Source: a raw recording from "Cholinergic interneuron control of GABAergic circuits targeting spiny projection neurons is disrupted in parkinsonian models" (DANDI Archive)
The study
The authors ask how striatal cholinergic interneurons, which release acetylcholine, influence GABAergic interneurons that regulate spiny projection neurons, comparing healthy mice with mouse models of Parkinson's disease.

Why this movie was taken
It is one of many repeated trials imaging electrically evoked acetylcholine release in 280 µm sagittal brain slices from control and model mice. This is a control mouse (C57BL/6 male; mouse 1, slice 1, field 4, trial 2); the caption names no drug. Two-photon imaging (920 nm) of GRAB-ACh3.0, a membrane sensor that brightens when it binds extracellular acetylcholine. Left: fluorescence, fixed contrast. Right: dF/F against the 3 s before the pulse, -20% (black) to +150% (white). The field is a disc 50 µm across, 0.13 µm per displayed pixel; black corners and central dot are unscanned. The clip has 240 frames, about 0.05 s apart, 0 to 12.28 s. One electrical pulse is logged at 4.95 s, from a bipolar electrode outside the field. Frames are smoothed over 3 frames and in space, more on the right; motion and bleaching are uncorrected; fine flicker is photon noise. No structures are labelled. The recording was not chosen for what it shows.

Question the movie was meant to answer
Does the sensor signal change around the electrical pulse, and if so when, where and for how long?

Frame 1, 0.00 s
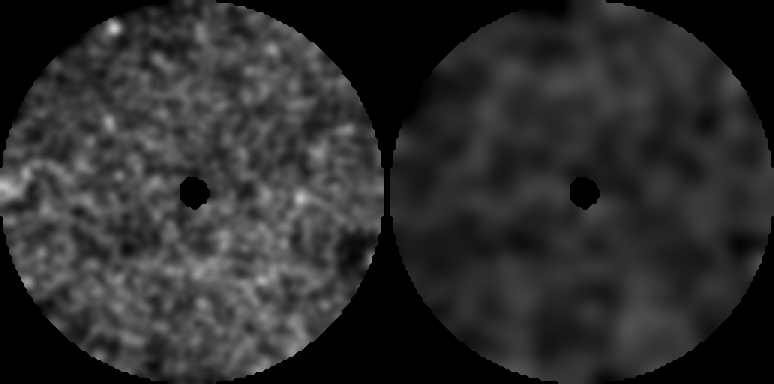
The striatal neuropil is at rest here, about five seconds before the pulse, with no local surge of acetylcholine. In the dF/F map the sensor sits close to its reference level everywhere, perhaps slightly above it, as slow bleaching before the reference window could produce; the patchiness is within what photon noise would give.

The acetylcholine comes mainly from cholinergic interneurons. They make up only a few percent of striatal neurons, but each one spreads a dense, varicose axon through the tissue. In slices they are known to fire spontaneously, while acetylcholinesterase rapidly clears what they release and muscarinic autoreceptors restrain further release. Acetylcholine reaching nicotinic receptors excites several GABAergic interneuron types, which in turn inhibit spiny projection neurons.

GRAB-ACh3.0 sits in the plasma membrane, so the fine, nearly continuous mottling probably reflects densely packed sensor-bearing processes too thin to resolve. A brighter strand at one edge may be a strongly expressing process, and the dark gap of about 5 µm near the opposite edge could be part of an unlabelled soma, a capillary or a fibre bundle.

The pulse should depolarise cholinergic axons directly, testing how much they release and how quickly it clears. Resting fluorescence alone cannot give the absolute acetylcholine tone.

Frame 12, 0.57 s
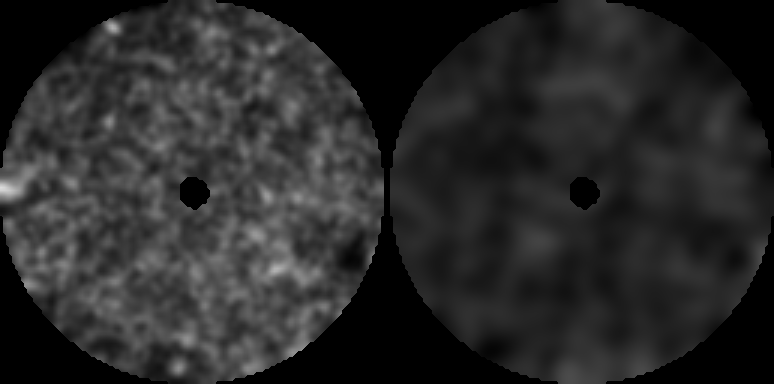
The striatal tissue stays at rest over this first half second, with no release of acetylcholine that stands out from the noise. The sensor dims evenly, from about 8% to 4% above its reference level, and the same early fall occurs in other recordings from this mouse, so bleaching explains it better than falling acetylcholine. The faint patches in the dF/F map rearrange from one moment to the next. Published decay times for this sensor range from about half a second to several seconds (0.9-3.7 s quoted for slices in PMC9363114), so a real local release should linger in one place over several frames, and none does.

This does not mean the cholinergic axons are silent. Pacemaking interneurons that fire out of step could release small amounts at scattered varicosities, which cholinesterase would clear before they add up to a signal detectable here. Any steady tone would be hidden in the reference level.

The bright strand at the edge and the dark gap opposite it hold their positions, which supports reading them as real structures. The strand's brightness wavers without a trend, so it gives no evidence of local release.

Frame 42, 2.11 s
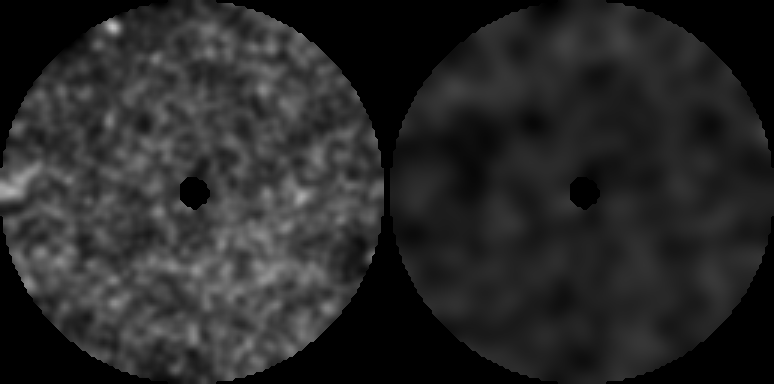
The striatal tissue remains at rest, and no acetylcholine release rises above the noise in these one and a half seconds. Faint patches in the dF/F map come and go in different places, with none persisting or spreading as a real release site should.

The cholinergic interneurons therefore show no sign of a large synchronous discharge on their own. Waves of striatal acetylcholine have been reported in behaving animals, where cortical and thalamic inputs help to coordinate these cells. Slicing cuts many of those inputs, so any firing here is probably sparse and out of step, although a 50 µm field says little about the wider network.

The edge strand dims and recovers without a trend, which fits noise or slight focus shifts better than release. The last frames enter the 3 s reference window, so any steady acetylcholine tone becomes part of the baseline against which the pulse response is measured.

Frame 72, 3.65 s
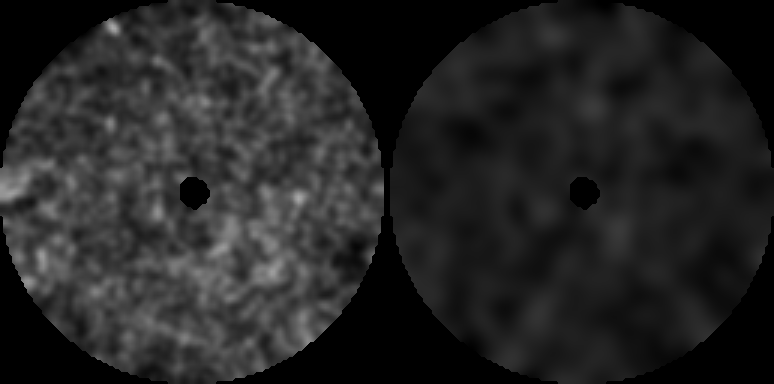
The striatal tissue is still at rest, and no acetylcholine release rises above the noise. Faint patches in the dF/F map again move about without persisting. This stretch lies within the reference window, which pulls its average toward zero, but the raw fluorescence shows no surge either. Sensor brightness is about 3% lower than at 2.11 s, continuing the gradual slide seen from the start, which fits slow bleaching better than falling acetylcholine tone.

The quiet matters for the coming pulse. Acetylcholine acting on muscarinic M2/M4 autoreceptors is known to restrain further release from cholinergic axons (PMC6587740). With no large release here for more than three seconds, the axons have probably not been freshly restrained in that way. Slower effects of the earlier trial, or of low-level pacemaking, cannot be excluded.

The edge strand and the dark gap stay in place, so the same tissue remains in view.

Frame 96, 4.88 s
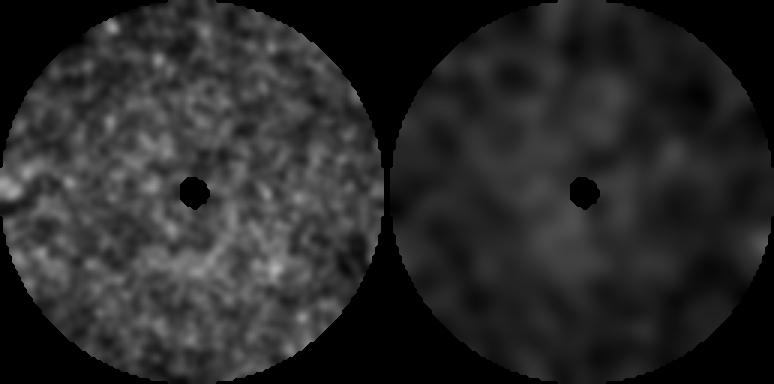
The striatal tissue stays at rest until at least 4.68 s, with only shifting patches in the dF/F map. At 4.88 s the sensor is modestly brighter across much of the central neuropil, less so toward the margins. The rise is broader than the earlier flicker, but a single moment cannot establish that acetylcholine has been released.

This time label falls just before the logged pulse at 4.95 s. Because the frames are averaged over three, the first post-pulse signal could be blended into this one, so the brightening is probably the leading edge of the evoked response. A spontaneous discharge or a noise excursion remains possible; a rise that continues would favour the pulse.

If it is evoked, depolarised cholinergic axons have begun to release acetylcholine from many varicosities at once, which would explain a diffuse rise better than a single hot spot. The edge strand and dark gap keep their places, so a large tissue shift is unlikely.

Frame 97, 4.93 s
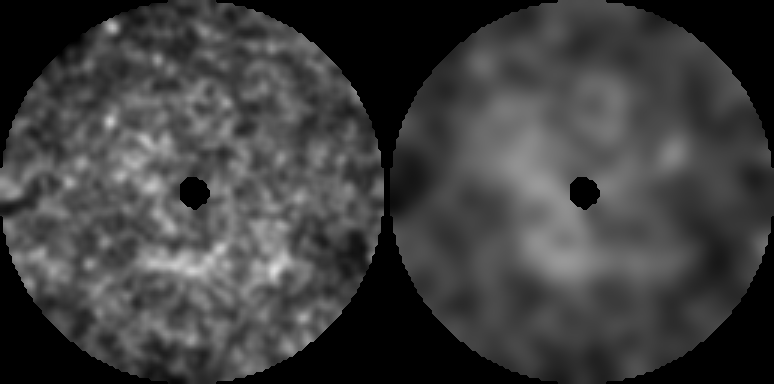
The cholinergic axons have very probably released acetylcholine in response to the pulse. The brightening suspected at 4.88 s has grown steeply and widely within 0.05 s, which makes a noise excursion unlikely. Although this label still precedes 4.95 s, three-frame averaging blends in post-pulse signal, so the exact onset and true rise speed cannot be read here.

The sensor rises across most of the neuropil, most strongly in an irregular band beside and below the centre, where dF/F reaches very roughly 70-80%. Near-simultaneous brightening fits many varicosities firing together better than diffusion from one source. The unevenness may reflect varicosity density, sensor expression or remaining noise; the margins lag, but centre and edge may also be sampled at different moments within a scan.

The dark gap stays dim, as expected if it has little sensor membrane. The edge strand does not join the rise, so it may not be a responsive sensor-bearing process, or it may have shifted slightly in focus.

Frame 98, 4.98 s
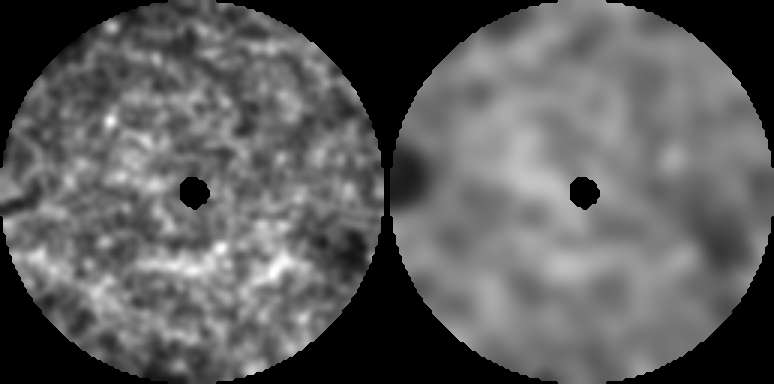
The cholinergic axons have now released acetylcholine across the whole field. In one 0.05 s step the sensor climbs from about 30% to 65% dF/F on average, with patches near 100%, and the raw fluorescence brightens too. The continued rise around the pulse makes spontaneous noise untenable as an explanation.

The margins have largely caught up with the centre. Free diffusion would probably carry acetylcholine only about 10 µm in this time, so a single central source is unlikely. Near-simultaneous release from many varicosities fits better, with the earlier lag probably reflecting scan timing blended by frame averaging; other recordings of this preparation show the same centre-first onset. Sensor binding also limits how fast the rise can appear.

The edge strand's site stays near zero dF/F while its raw brightness and position are unchanged. That favours autofluorescent or otherwise unresponsive material over a focus shift. The dark gap rises less than its surroundings, consistent with sparse sensor membrane. Acetylcholine this widespread could reach nicotinic receptors on GABAergic interneurons, but their response is not visible here.

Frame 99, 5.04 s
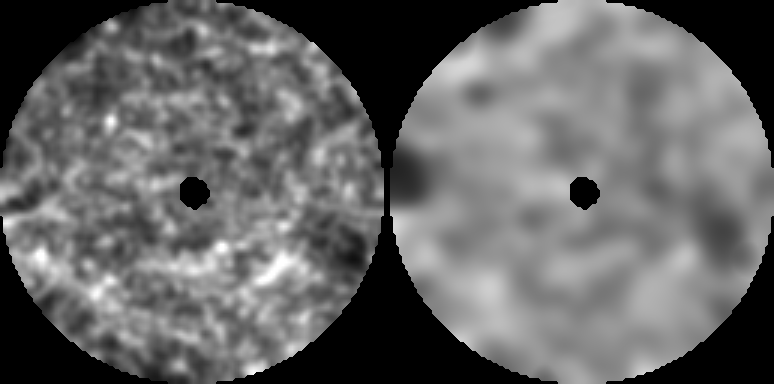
The acetylcholine response is nearing its ceiling. After the steep climb at 4.98 s, the sensor gains only about another 10% dF/F, to about 76% on average. That gain is at the margins, which rise from about 58% to 78% with patches above 100%, while the centre has levelled off. The margins catching up supports the earlier reading of a scan-timing lag rather than an outward-spreading source.

The slowing probably means that the synchronous release from cholinergic varicosities is over and sensor binding is approaching its peak. Free acetylcholine may already be falling as cholinesterase acts, because the sensor's slower off-rate would hide an early decline.

Small dim spots beside brighter neuropil partly persist from 4.98 s, and some may mark sparse sensor membrane. The dark gap still responds less than the neuropil. The edge strand is still there and no dimmer than before the pulse; it merely loses contrast as the neuropil around it brightens, including a responsive patch alongside. Its weak response therefore fits material carrying little working sensor, rather than movement.

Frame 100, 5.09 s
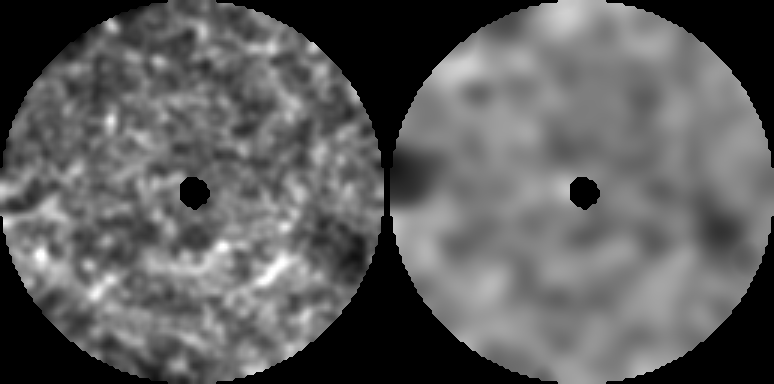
The acetylcholine response has just passed its peak, about 0.14 s after the pulse. The sensor dims across most of the neuropil, from about 76% to 67% dF/F on average, with no matching rise elsewhere. The step is far larger than the roughly 1% flicker of the field average, so the turn is real.

Release from the cholinergic varicosities has probably ended, leaving cholinesterase to hydrolyse the transmitter. If free acetylcholine were already largely gone, a half-second sensor off-rate would predict a loss of about this size, so the dimming may report unbinding more than clearance itself.

The decline is broad, as expected if enzyme throughout the tissue removes acetylcholine locally. Patches above 90% remain near the margins and beside the centre, but neighbouring frames share raw data through averaging, so their persistence does not establish release hot spots. The dark gap and the strand's site still respond weakly, again suggesting little responsive sensor membrane there rather than delayed release.

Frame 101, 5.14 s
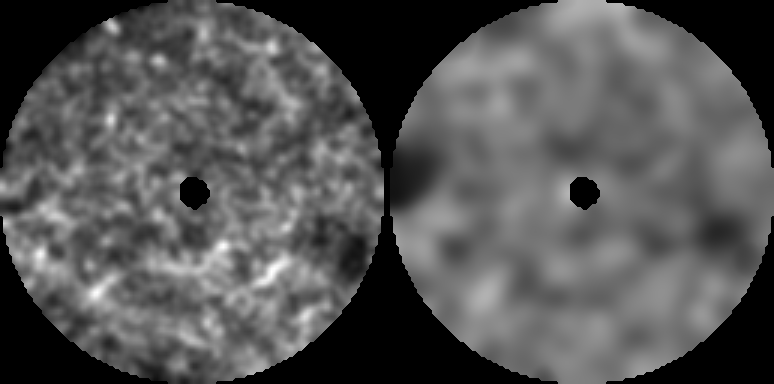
The acetylcholine response is now in decline, 0.19 s after the pulse. The sensor dims a second time across most of the neuropil, from about 67% to 56% dF/F. Two falls in a row make the peak near 5.04 s more secure.

The loss since the peak, about a quarter in 0.1 s, is somewhat more than a half-second sensor off-rate would give even with no rebinding. Cholinesterase has therefore probably already removed much of the free acetylcholine, and the sensor's afterglow may outlast the exposure of nicotinic receptors. The fall is tissue-wide, with no retreat toward a source, as local hydrolysis predicts.

A dim spot near the upper margin has largely filled in while others have deepened, so I now give less weight to these small spots as sparse sensor membrane. The strand's site returns to its pre-pulse dF/F after a small, brief rise, while the strand keeps its raw brightness and place. Most of that brief rise could be signal blurred in from the responsive neuropil beside it.

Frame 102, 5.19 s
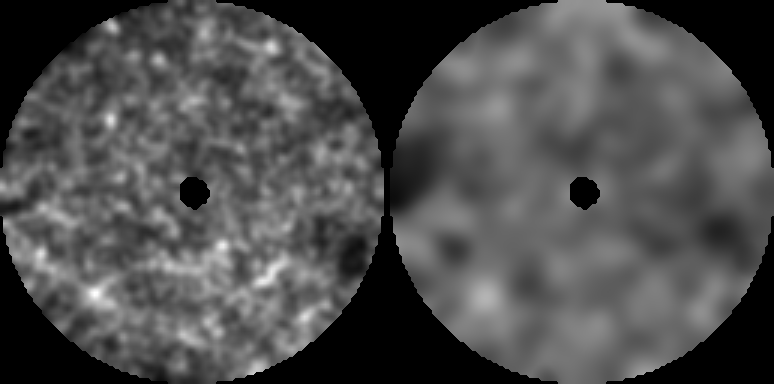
Acetylcholine's signal keeps falling, 0.24 s after the pulse. The sensor dims across most of the neuropil for a third step, from about 56% to 47% dF/F, again without retreating toward any one source. Cholinergic axons therefore show no sign of a second, tissue-wide release.

From the peak near 76%, over a third of the signal has gone in 0.15 s. That is faster than a half-second off-rate predicts, so the sensor probably unbinds faster in this slice, perhaps because of temperature. Unbinding cannot outrun clearance for long, so free acetylcholine is probably already low, which fits rapid hydrolysis by cholinesterase.

One patch in the lower neuropil stays near 90-100%, about twice the field average and well beyond the flicker. It was among the brightest spots from 4.98 s, so it is more likely a site of strong response or slow clearance than noise. Continued local release there is possible but not shown. The dark gap and the strand's site remain dim.

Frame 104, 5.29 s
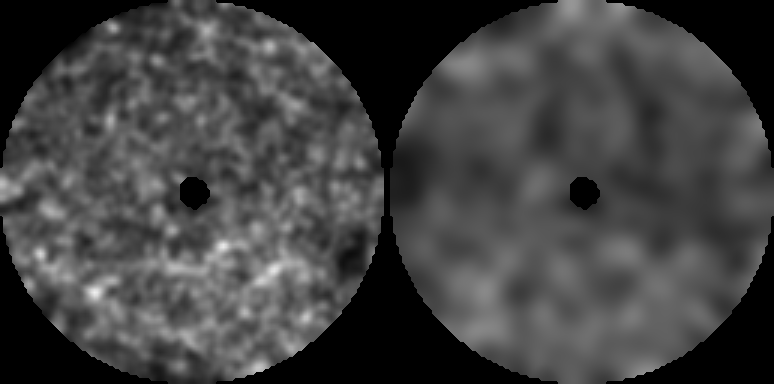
Cholinergic transmission keeps fading, with no sign of renewed release. By 0.34 s after the pulse the sensor has fallen from about 47% to 34% dF/F, less than half its peak. It dims at both steps, across nearly all the neuropil.

This halving within about 0.23 s of the peak strengthens the doubt about a half-second off-rate, which would leave closer to 50% of the signal after 0.34 s even without further clearance. Decay times quoted for this sensor in slices are slower still, 0.9-3.7 s (PMC9363114). The sensor probably unbinds faster here. Its fall still sets only an upper limit on how long free acetylcholine lasted, and cholinesterase has probably removed most of it already.

The bright patch in the lower neuropil is fading too, to about 67%, which argues against sustained release there. The lower neuropil as a whole now holds about 43%, against 27-34% elsewhere, although all parts except the slightly weaker side with the dark gap reached nearly the same peak. Slower clearance or longer release there could do this; the difference is too large for noise. The strand stays bright and in place with dF/F near zero.

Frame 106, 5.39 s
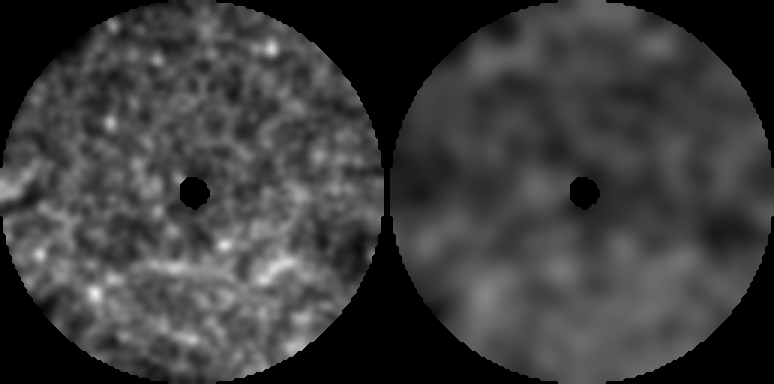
Acetylcholine's signal is still fading, and the cholinergic axons show no new tissue-wide release. By 0.44 s after the pulse, the sensor averages about 27% dF/F, about a third of its peak. Each step removes less signal than the steep early falls did, as expected when bound sensor empties roughly exponentially. The fall since 5.04 s suggests a time constant near 0.3 s, combining sensor unbinding with whatever clearance by cholinesterase remains.

The lower neuropil holds about 39%, while the rest averages 22-23%. The gap between them has widened since the peak, so the lower part is decaying more slowly rather than simply having responded more. Slower local clearance or lingering release is possible. Fine processes stand out there in the raw image because they brightened with the response and are fading with it, and nothing shows the tissue shifting, so a focus change is a weaker explanation.

The dark gap still reads roughly 15-20%, a little below its surroundings. With so little sensor membrane its dF/F is noisy and gives no evidence of faster clearance there.

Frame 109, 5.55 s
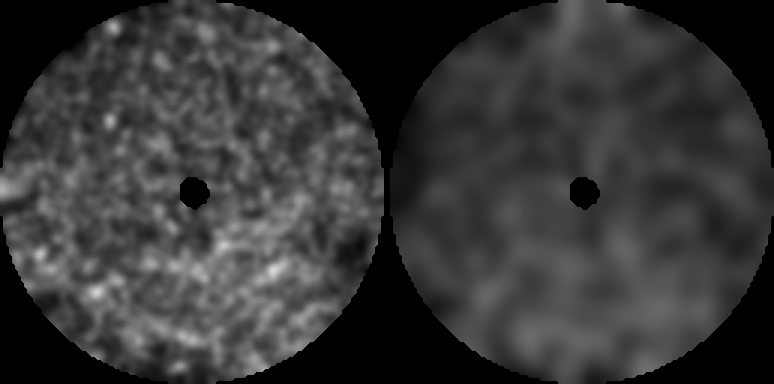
The acetylcholine signal is still declining 0.60 s after the pulse, but more slowly. The sensor averages about 21% dF/F, about a quarter of its peak, down from 27% at 5.39 s. The 0.3 s time constant predicts about 15%, so a slower tail has begun; the difference is several times the flicker of the field average. Such a tail could come from lingering acetylcholine, low-level release or the sensor's own kinetics.

The brightest patches in the lower neuropil fade with their surroundings, so no cholinergic release site appears to stay active there. That region as a whole holds about 32%, roughly twice the 16-18% elsewhere, and so carries much of the tail. A local difference in clearance or in the duration of release is the likelier reading, although a small focus drift cannot be ruled out. A streak at the upper margin is also relatively bright, but its shape varies too much to call it release.

The dark gap has fallen to about 10%, fading along with the neuropil.

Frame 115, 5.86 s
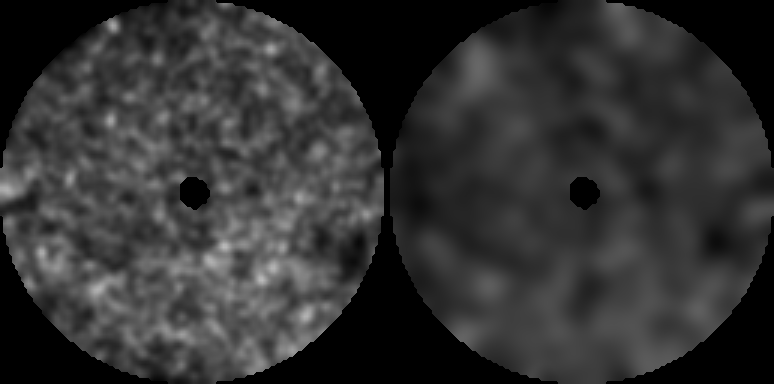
The acetylcholine signal is approaching rest 0.91 s after the pulse, and the cholinergic axons have produced no second tissue-wide release. The sensor falls from about 21% to 15% dF/F, losing signal more gradually than before. A 0.3 s time constant would leave only about 5% by now, so the slower tail is well supported, and baseline error of a percent or two cannot account for it. Heterogeneous sensor unbinding, lingering acetylcholine or some asynchronous release could produce it.

The lower neuropil remains brighter, at about 23% against 11-14% elsewhere, but the contrast is shrinking as all parts fade, so nothing points to continuing release there. A small patch near the upper margin brightens from about 5.75 s to perhaps 45%. Spontaneous release from a few varicosities is possible, but frame averaging links these moments and the raw fluorescence shows no clear matching surge, so noise is likelier unless it persists.

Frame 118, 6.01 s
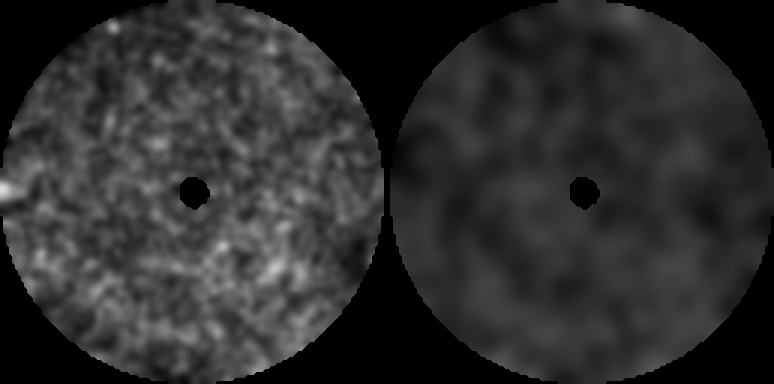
The acetylcholine signal has almost settled 1.06 s after the pulse, and the cholinergic axons show no renewed release. The sensor averages about 10% dF/F, down from 15% at 5.86 s. Because it sat at about -2% just before the pulse and drifts only slowly, this remainder is real signal from the slow tail, although it cannot say whether free acetylcholine lingers or the sensor is slow to let go.

The small patch near the upper margin is still visible at 5.91 s and has fallen to the background by 5.96 s. That is faster than the roughly 0.3 s decay of the evoked signal would allow, which favours noise over release from a few varicosities. The lower neuropil still stands out slightly in dF/F, at about 14% against 7-9% elsewhere, so its slower decay is nearly complete.

The edge strand is easier to see again in the raw image because the neuropil around it has dimmed; its own brightness and position have hardly changed.

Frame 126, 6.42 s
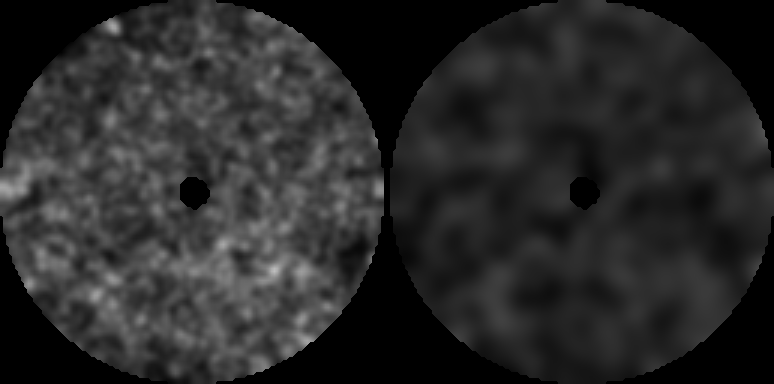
The acetylcholine signal has almost returned to its pre-pulse level 1.47 s after the pulse, and the cholinergic axons show no renewed release. The sensor drifts down from about 10% to 4% dF/F across the neuropil, mostly by 6.27 s, and then changes little beyond the flicker. The lower neuropil falls into line with the rest over the same stretch. This further fall confirms a slow tail rather than a fixed baseline offset, and it is too quick for the gradual bleaching seen before the pulse. The tail could be slow sensor unbinding or the last acetylcholine being cleared; the movie cannot separate them.

Brief patches in the upper neuropil shift place within 0.05-0.1 s, so they look like noise rather than release from individual varicosities. The edge strand shows as a bent process around 6.17-6.27 s and looks blurrier at other moments, but its brightness and place vary no more than noise would make them. The dark gap also remains in place, so there is no sign of a tissue shift.

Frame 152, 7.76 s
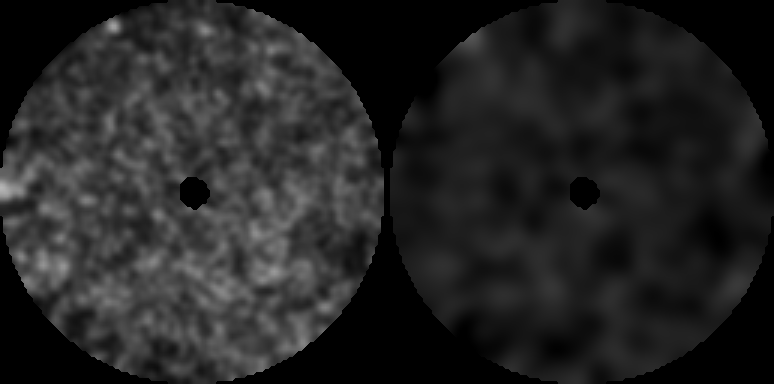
The striatal tissue is back at rest 2.81 s after the pulse, and the cholinergic axons show no second release. The sensor slips from about 4% dF/F to zero by around 7.3 s and to about -2%, the level it held just before the pulse, by about 7.7 s. The slow tail has therefore ended, although bleaching could account for these last few percent, so the match does not prove that acetylcholine tone is exactly what it was before.

The return to baseline throughout the neuropil fits a single synchronous release, with cholinesterase clearing it and no lasting rise in tone. Pacemaking probably continues, but too sparsely or too far out of step to register. Faint patches still move about without persisting.

A dim dF/F patch recurs beside the dark gap from 6.89 s, and the raw fluorescence there is also low. Noise over sparse sensor membrane is likelier than a local fall in acetylcholine.

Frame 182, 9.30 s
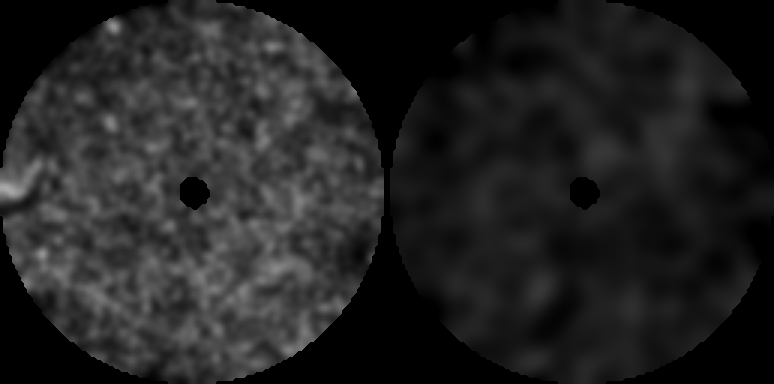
The striatal tissue stays at rest through 4.35 s after the pulse, and the cholinergic axons show no delayed or spontaneous tissue-wide release. The sensor slides slowly from about -1% to -3% dF/F. So small and gradual a dip fits bleaching better than acetylcholine tone falling below its pre-pulse level. Cholinergic interneurons do pause after activation: behavioural pauses typically last 200-300 ms, up to about a second (PMC8878708), but a slow afterhyperpolarisation following bursts can last several seconds (PMC6587740). A small drop in tone of that kind cannot be excluded, although the steady slide resembles the drift seen before the pulse.

Faint dF/F patches, including one beside the centre at 9.30 s, appear in different places from one sampled moment to the next, so they do not identify active varicosities.

The edge strand keeps its bent shape and its place, with no dF/F rise at its site, which supports one real structure that does not respond to acetylcholine. The dark gap also remains.

